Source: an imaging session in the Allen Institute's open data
# A visual cortex neuron that fires on brief surges of input, and lets most of them pass

This neuron fired rarely. In 24 minutes of watching moving stripes, its cell body produced 82 detectable firing events. Its dendrites were busy throughout, receiving glutamate for every direction of motion.

Because input and output were recorded together, the session shows what was special about those few moments. The cell tended to fire when glutamate rose across its branches for about 175 ms. Yet most surges passed without detectable firing, including about three in four of the largest. A surge was over three times as likely to succeed when the stripes moved in the cell's preferred direction as when they moved the opposite way, although the surges were the same size at the sampled synapses. The summed excitation says a good deal about when this cell fires, and surprisingly little about which direction it prefers.

## The cell and the experiment

An excitatory neuron in primary visual cortex collects thousands of synapses from nearby cortical cells, the thalamus and other areas. Each releases glutamate when its own source cell is active. The neuron weighs this excitation against inhibition and turns a small part of it into spikes. Many such neurons prefer stripes of one orientation, and some also prefer one of the two directions in which those stripes can move.

The cell studied here belonged to a six-month-old male wild-type mouse. It seems to have been unusually superficial: the two imaging planes were logged at depths of 55 and 62 µm, and the cell body was recorded in the deeper one. Its dendrites fanned out sideways for well over 100 µm. It was probably a pyramidal cell at the top of layer 2, though no marker confirms this.

A fast green sensor, iGluSnFR4f, reported glutamate at 34 sites active enough to detect, on about ten short stretches of dendrite. Sensors of this family resolve single synapses in the living brain (Nature Methods 2025, PMC12904790), so each site is treated here as one input. A red sensor, jRGECO1a, reported calcium in the cell body. A "firing event" is an abrupt rise in that calcium, with rises less than a second apart counted as one. It probably reflects a spike or a burst, and some lone spikes will have been missed.

The mouse saw coarse gratings drifting at two cycles per second, for two seconds at a time, with one-second gaps. Eight directions and a blank each appeared 50 times. Signal sizes are percentage changes in fluorescence from the level during blanks and gaps, called grey. "Pooled glutamate" is the average of all 34 inputs. Running and pupil size were not available. All measurements come from this one cell in one mouse.

## 1. The inputs lean towards the cell's axis but not its direction

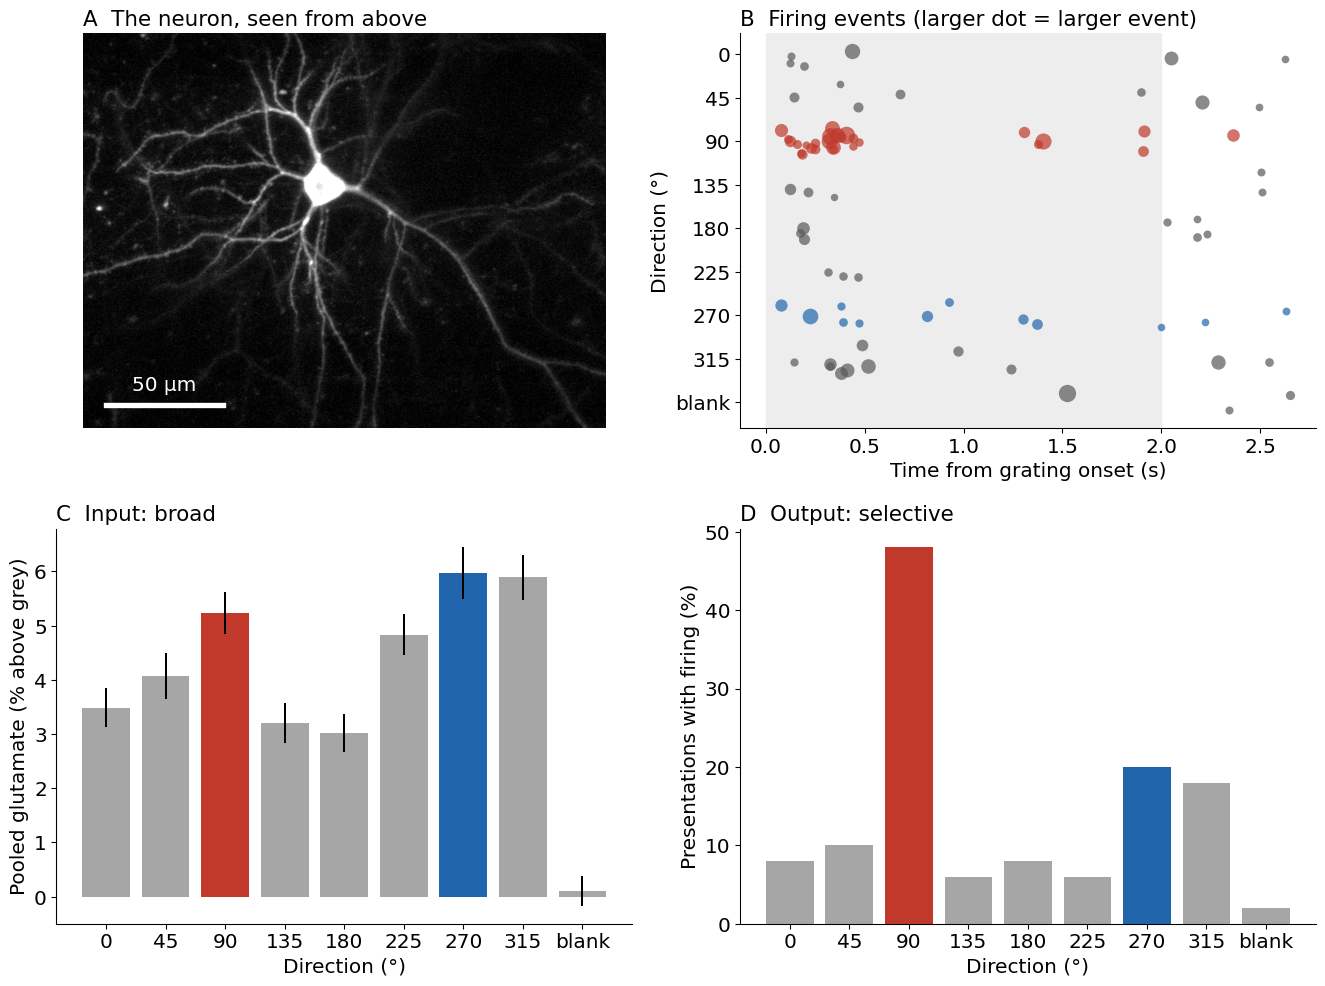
The cell preferred motion at 90°. It fired on 24 of 50 presentations of that direction, against 10 for the opposite direction, 270°, and 9 for 315°. The other five directions drew three to five each, and the blank drew one. None of 5,000 shuffles of the direction labels produced a preference this strong. Even so, the best stimulus failed half the time. Events ranged from 13% to 190% in size, with a median of 41%, so a minority of probable bursts supplied much of the output.

The input was far broader. Every direction raised pooled glutamate, by 3.0% to 6.0%, while the blank left it at 0.1%. The inputs did lean towards the cell's axis of motion: the 90°–270° axis gave 5.6% and the perpendicular axis 3.3%, though the oblique 315° gave as much as either direction on the cell's axis. Of 29 tuned inputs, 16 preferred an orientation within 22.5° of the cell's own, where about seven would be expected by chance.

Within that axis the match ended. The preferred direction gave 5.2% and its opposite 6.0%, a difference within the noise. Six inputs responded best to 90° and six to 270°. The inputs did carry the information. Their pattern distinguished the two directions on 85% of held-out presentations, whereas their average did so on 49%, which is chance.

A modest bias in excitation, sharpened by the spike threshold, could explain the choice of axis. It does not readily explain the choice of direction, or why 225° drew almost no firing from nearly as much glutamate as 90°. Thirty-four inputs are a small sample, however. They are compatible with a true input at 90° anywhere from 0.6 to 1.2 times that at 270°, and a steep threshold could amplify a small advantage.

## 2. Firing coincides with a brief surge across the dendrites

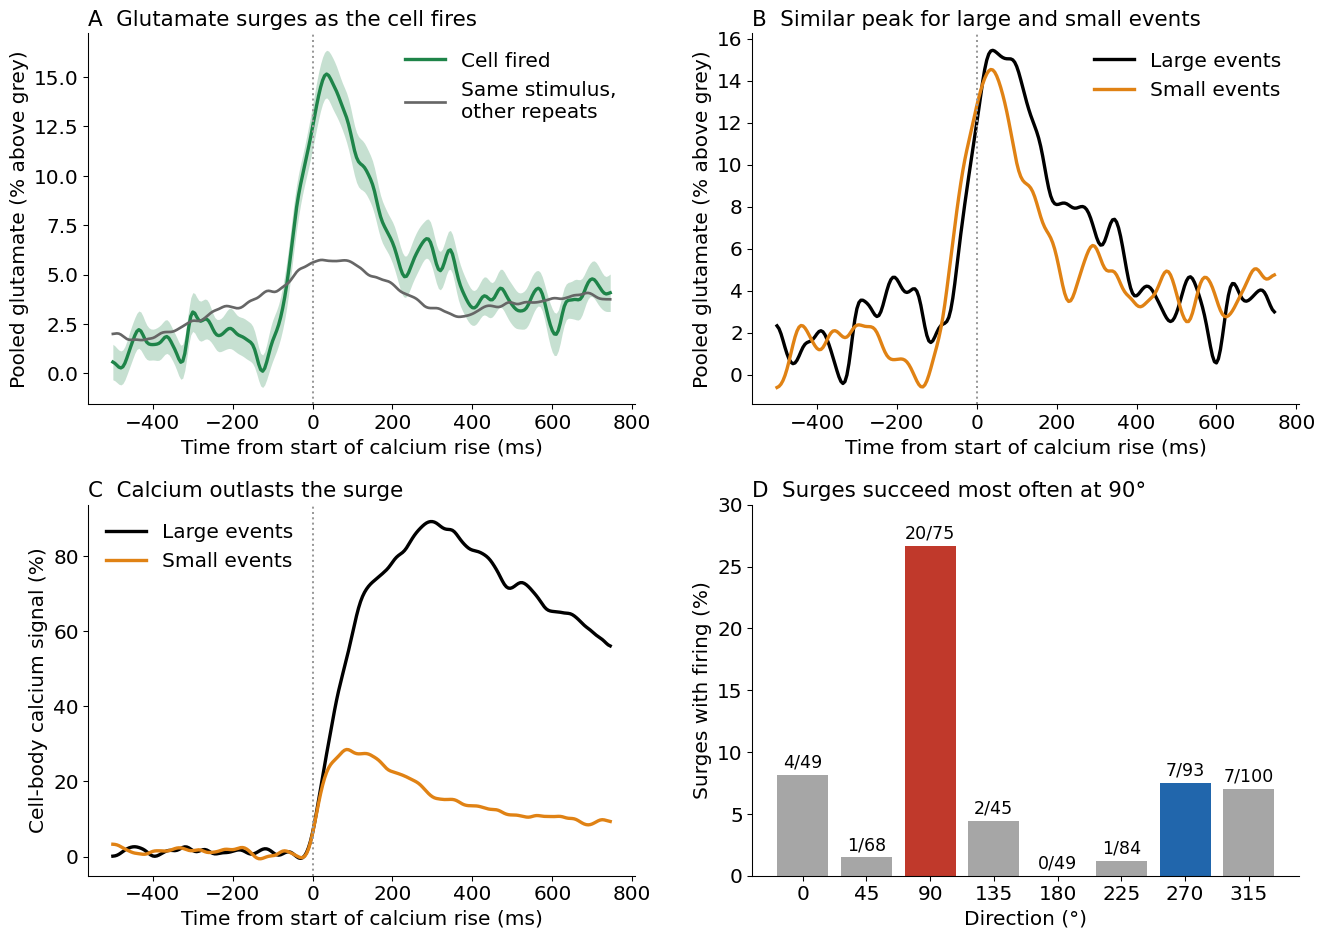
In the first 100 ms of a firing event, pooled glutamate stood 14.0% above grey. At the same moment in other repeats of the same stimulus it stood at 5.7%. The excess appeared in 62 of the 76 events with a clean start, and was about ten times the spread expected by chance. It reached half its height 25 ms before the calcium began to rise, peaked 35 ms after, and had halved again by 150 ms.

The surge needed no grating on the screen. The 16 clean events that fell during grey periods came with a pooled signal of 12.3%, where 0.5% was expected. The cell therefore fired at a similar level of input whether or not stripes were present.

The extra glutamate was widely spread. Averaged over events, 33 of the 34 inputs rose, 23 of them significantly. Without the five clearest contributors, the average excess kept 85% of its size. Inputs tuned like the cell contributed no more than the others. Any single surge was more modest than this average suggests: three or four inputs were strongly active, against two in matched repeats.

Calcium light leaking into the glutamate signal cannot explain the surge. Half a second after the event began, the glutamate excess was gone while calcium was still 35% above rest. Large and small events differed more than threefold in calcium but had nearly the same glutamate, 14.8% and 13.6%. Both imaging planes showed the surge. It also survived correction for changes in the cell body's green brightness, a rough gauge of tissue movement.

The likely mechanism is a moment of joint firing in the surrounding network, which lifts the cell to threshold. The recording shows coincidence, not cause. Most of the surge comes after the calcium starts to rise, and its early lead was clear only in the second half of the session. Glutamate also dipped 100 to 200 ms before firing, but that dip depended on how the start of an event was defined.

## 3. Equal surges have unequal effects

Surges were common. Pooled glutamate, averaged over 100 ms, peaked above 14% on 684 occasions, about once every two seconds. Stimulus drive, chance overlap and measurement noise would produce about two thirds as many even if the inputs fluctuated independently. The peaks accompanied 51 of the 82 firing events, so only 7% came with firing. Size mattered: the cell fired on 3% of peaks between 14% and 18%, and on about a quarter of those above 26%.

The outcome also depended strongly on the stimulus. During 90° motion, 20 of 75 surges came with firing, or 27%. During 270° motion, 7 of 93 did, or 8% (p < 0.01). The two sets had the same average height, 20%. The advantage for 90° held with both looser and stricter definitions of a surge.

Something outside the pooled signal therefore favours 90°. One candidate is inhibition, which the glutamate sensor cannot see. Other work in mouse layer 2/3 has linked direction preference to a spatial offset between a cell's excitatory and inhibitory sources (Rossi, Harris and Carandini, Nature 2020). With such an offset, inhibition would meet excitation in one direction and miss it in the other. A second candidate is a set of strong or unsampled synapses that favour 90°. The sensor reports glutamate arriving, not the current it produces, so this session cannot decide between them.

## 4. The cell responds mainly in the first half second

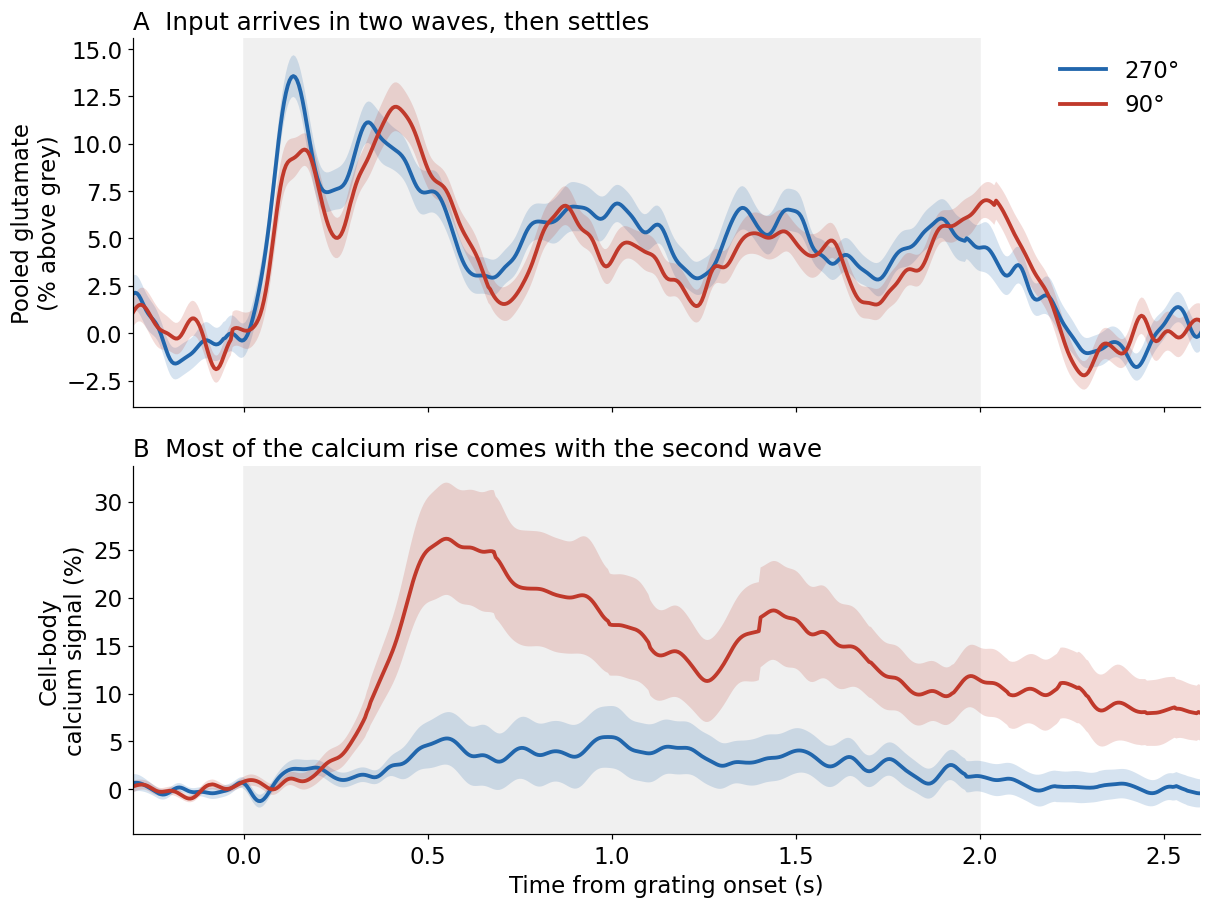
Pooled glutamate reached half its first peak about 90 ms after a grating appeared. Along the preferred axis it came in two waves, the first at 140 to 170 ms and the second at 335 to 410 ms. It then settled into a lower, rippling plateau. The first wave was larger for the less effective direction, averaging 10.3% at 270° against 7.6% at 90°. Two sharply transient inputs accounted for most of that difference.

The cell's average calcium response to 90° rose with the second wave, reaching half its height at about 400 ms. The cell was not deaf to the first wave, since 20 of its 64 events during gratings began within 250 ms.

After the second wave it fired much less. Of those 64 events, 49 began in the first 0.55 s. Counting closely repeated rises separately adds about ten, mostly late, and the rate then falls about fivefold for the remaining 1.5 s. At 90° the late firing kept time with the stripes. All ten late rises began within the same 210 ms of the half-second cycle, as the glutamate ripple climbed. The second wave is probably the first and largest beat of that rhythm.

The input faded less than the output. Pooled glutamate fell from 5.7% to 4.1% across all directions, and by half at 90°. Surges kept arriving, but 17% of early ones came with firing against 3% of late ones. Late surges were weaker than they looked, however. When half the inputs marked a surge, the other half stood at 10% early and only 7% late. Allowing for the stronger early drive leaves a roughly threefold early advantage overall, and none detectable at 90°.

The neuron thus emphasises the start of a stimulus more than its input does. A steep spike threshold acting on fading excitation could explain much of this. Slowly building inhibition or adaptation in the cell itself could supply the rest.

## 5. The inputs carry very different messages in time

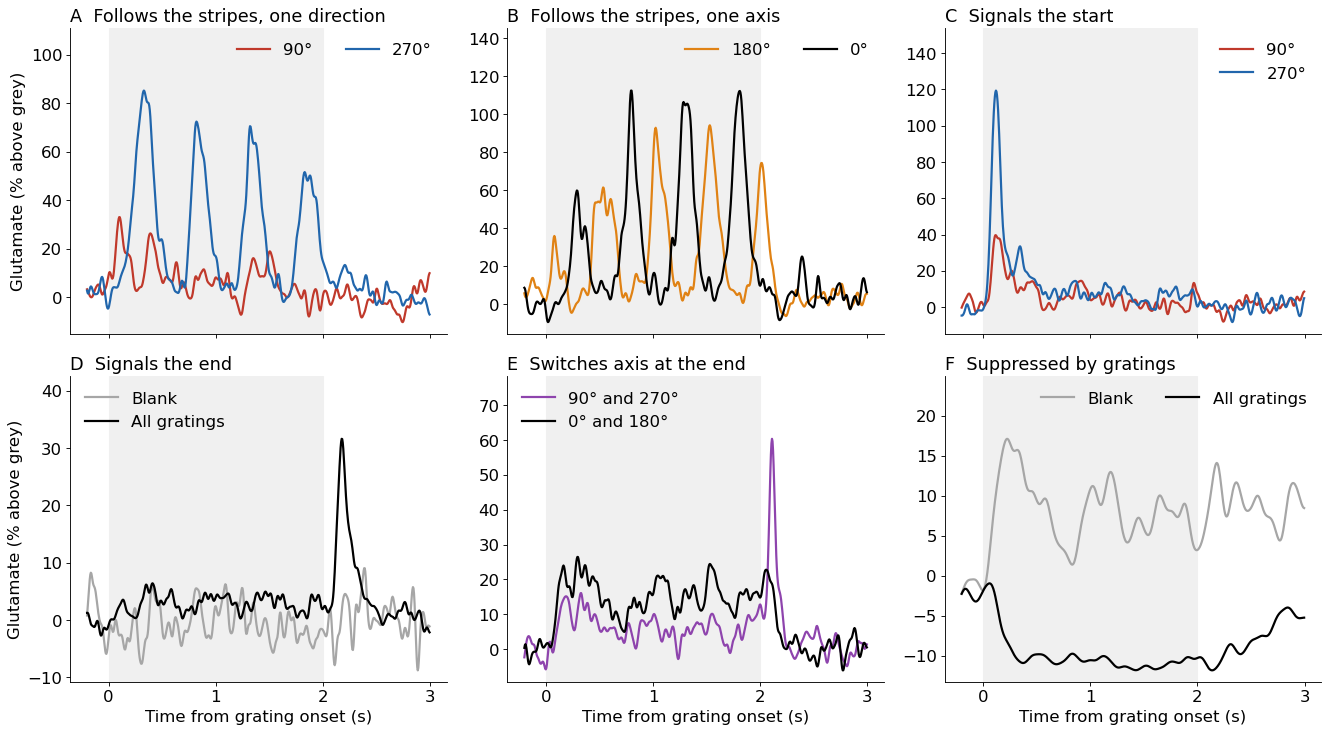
Most inputs were tuned and stable. Twenty-nine of 34 distinguished among directions, and their tuning curves in the two halves of the session had a median correlation of 0.83. Twenty-five pulsed in step with the passing stripes, and none did so during the blank. This is the behaviour of source cells that are sensitive to the position of light and dark bars, such as cortical simple cells or thalamic relay cells.

The pulses were poorly aligned with one another. For any one direction, the rhythmic inputs peaked at scattered points in the half-second cycle. Their sum kept at most 55% of the rhythm it would have had if they were in step. Alignment was greatest at 90°, where it marginally exceeded chance, but the pooled ripple there was not reliably larger than at 270°.

Pooling therefore discards much of what single synapses convey. With their timing included, the 34 inputs identified which of eight directions was shown on 88% of held-out presentations. Their mean levels achieved 69%. Their pooled average achieved 17%, little above chance, or about 30% with its timing.

Five inputs stood out from this pattern.

Two signalled mainly the start of a grating. At 270° they peaked 105 and 120 ms after onset, roughly doubling in brightness, in a pulse about 100 ms wide. They then fell to 6–7% although the stripes kept moving. Each responded on most presentations. Despite their resemblance, their trial-to-trial sizes were unrelated (correlation 0.05), so they were not one synapse seen twice. Their source cells may adapt quickly, or their terminals may depress after the first release.

One signalled mainly the end. It gave a pulse of about 30%, peaking 170 ms after the stripes vanished, whatever their direction. The end of a blank drew nothing from it.

One changed its preference when the grating ended. During motion it favoured the 0°–180° axis, by about 15% to 5%. Just after the stripes vanished it favoured the perpendicular axis, by about 40% to 16%. The reversal appeared in both odd and even repeats. A plausible guess is that its source cell is inhibited by the perpendicular stripes and rebounds when they disappear.

One was suppressed by every grating, sitting about 11% below grey and 16% to 20% below its level during blanks. It rose when a blank began, so the blank may not have looked exactly like the gaps. It resembles the suppressed-by-contrast cells known from the mouse visual pathway. It was also among the inputs that rose most when the neuron fired. A synapse that opposes the stimulus on average can thus still join the surges that accompany output.

## 6. Weak coupling is enough to make large surges

Apart from their stimulus responses, the inputs were nearly independent. The trial-to-trial fluctuations of a pair correlated by only 0.025 on a 100 ms scale, a figure that measurement noise pushes down. No pair exceeded 0.12, and no tight group stood out.

The coupling was consistent, however, being positive in 89% of pairs. It was almost as strong between the two imaging planes, at 0.022, and was unchanged by allowing for tissue movement. Arousal, eye movements or glutamate spilling from surrounding synapses could all contribute to it. The shared fluctuation was about 150 ms wide, close to the width of the surge that accompanied firing.

This faint coupling mattered for the extremes. Pooled glutamate exceeded 22% on 134 occasions. When each input was drawn from a different repeat of the same stimulus, it did so only 36 to 45 times. Shared fluctuation therefore tripled the number of large surges. With thousands of synapses, private noise should average away still further and leave the shared part in control. Intracellular recordings in awake mouse visual cortex likewise point to short pulses of correlated synaptic input (PLoS Biology 2016, PMC4758619).

Position on the dendrite mattered little. Inputs within 10 µm of each other were slightly more coupled than distant ones, 0.036 against 0.025, which glutamate spread or optical overlap could explain. They were no more alike in tuning. The 27 close pairs of tuned inputs differed in preferred orientation by 51° on average, and distant pairs by 42°. This small sample shows no sign of like-tuned clusters.

## 7. The output's preference weakened while the inputs kept their tuning

The cell fired on 12 of 25 presentations of 90° in each half of the session. But those events shrank from a median of 96% to 35% (p = 0.001). Meanwhile, presentations of other directions that drew firing rose from 12 to 26. In the first half, 11 of the 15 large events during gratings belonged to 90°. In the second half only 3 of 12 did.

Measured by average calcium, the direction preference nearly vanished. The response to 90° fell from 22% to 7%, while that to 315° rose from 2% to about the same level. Fading of the sensor is an unlikely cause, because other stimuli still drew events above 100% late in the session. Pooled glutamate fell by about a fifth at both 90° and 270°, leaving their balance unchanged.

A small loss of drive may have been enough to turn bursts into shorter responses at the preferred direction. A change in arousal is equally possible. In the final two minutes the tissue appears to have moved more, with 13% of samples in the cell-body plane lost against 1–2% earlier. Sustained glutamate nearly doubled then, from 3.8% to 7.3%, yet the cell fired only twice. The mouse may have begun to run. Leaving out those minutes does not change the cell's preference for 90° or the input's lack of it. These changes rest on few events and were noticed after the fact.

## What this cell suggests

The measurements suggest that firing has three ingredients. Tuned excitation raises the input for every grating, most at its start and somewhat more along one axis. Brief fluctuations shared across the dendrites mark the moments at which the cell fires. A third factor, missing from the pooled signal, helps decide which of those moments succeed. It favours one direction and, less certainly, the first half second of a stimulus.

The first two were observed in this cell. The third is inferred from what they leave unexplained. Inhibition is one guess and strong or unsampled synapses another, and recording the currents in a cell like this would separate them. If inhibition decides, the two directions should deliver similar excitatory current, with inhibition stronger or better timed for the opposite one. If the excitatory synapses decide, their current should itself favour the preferred direction.

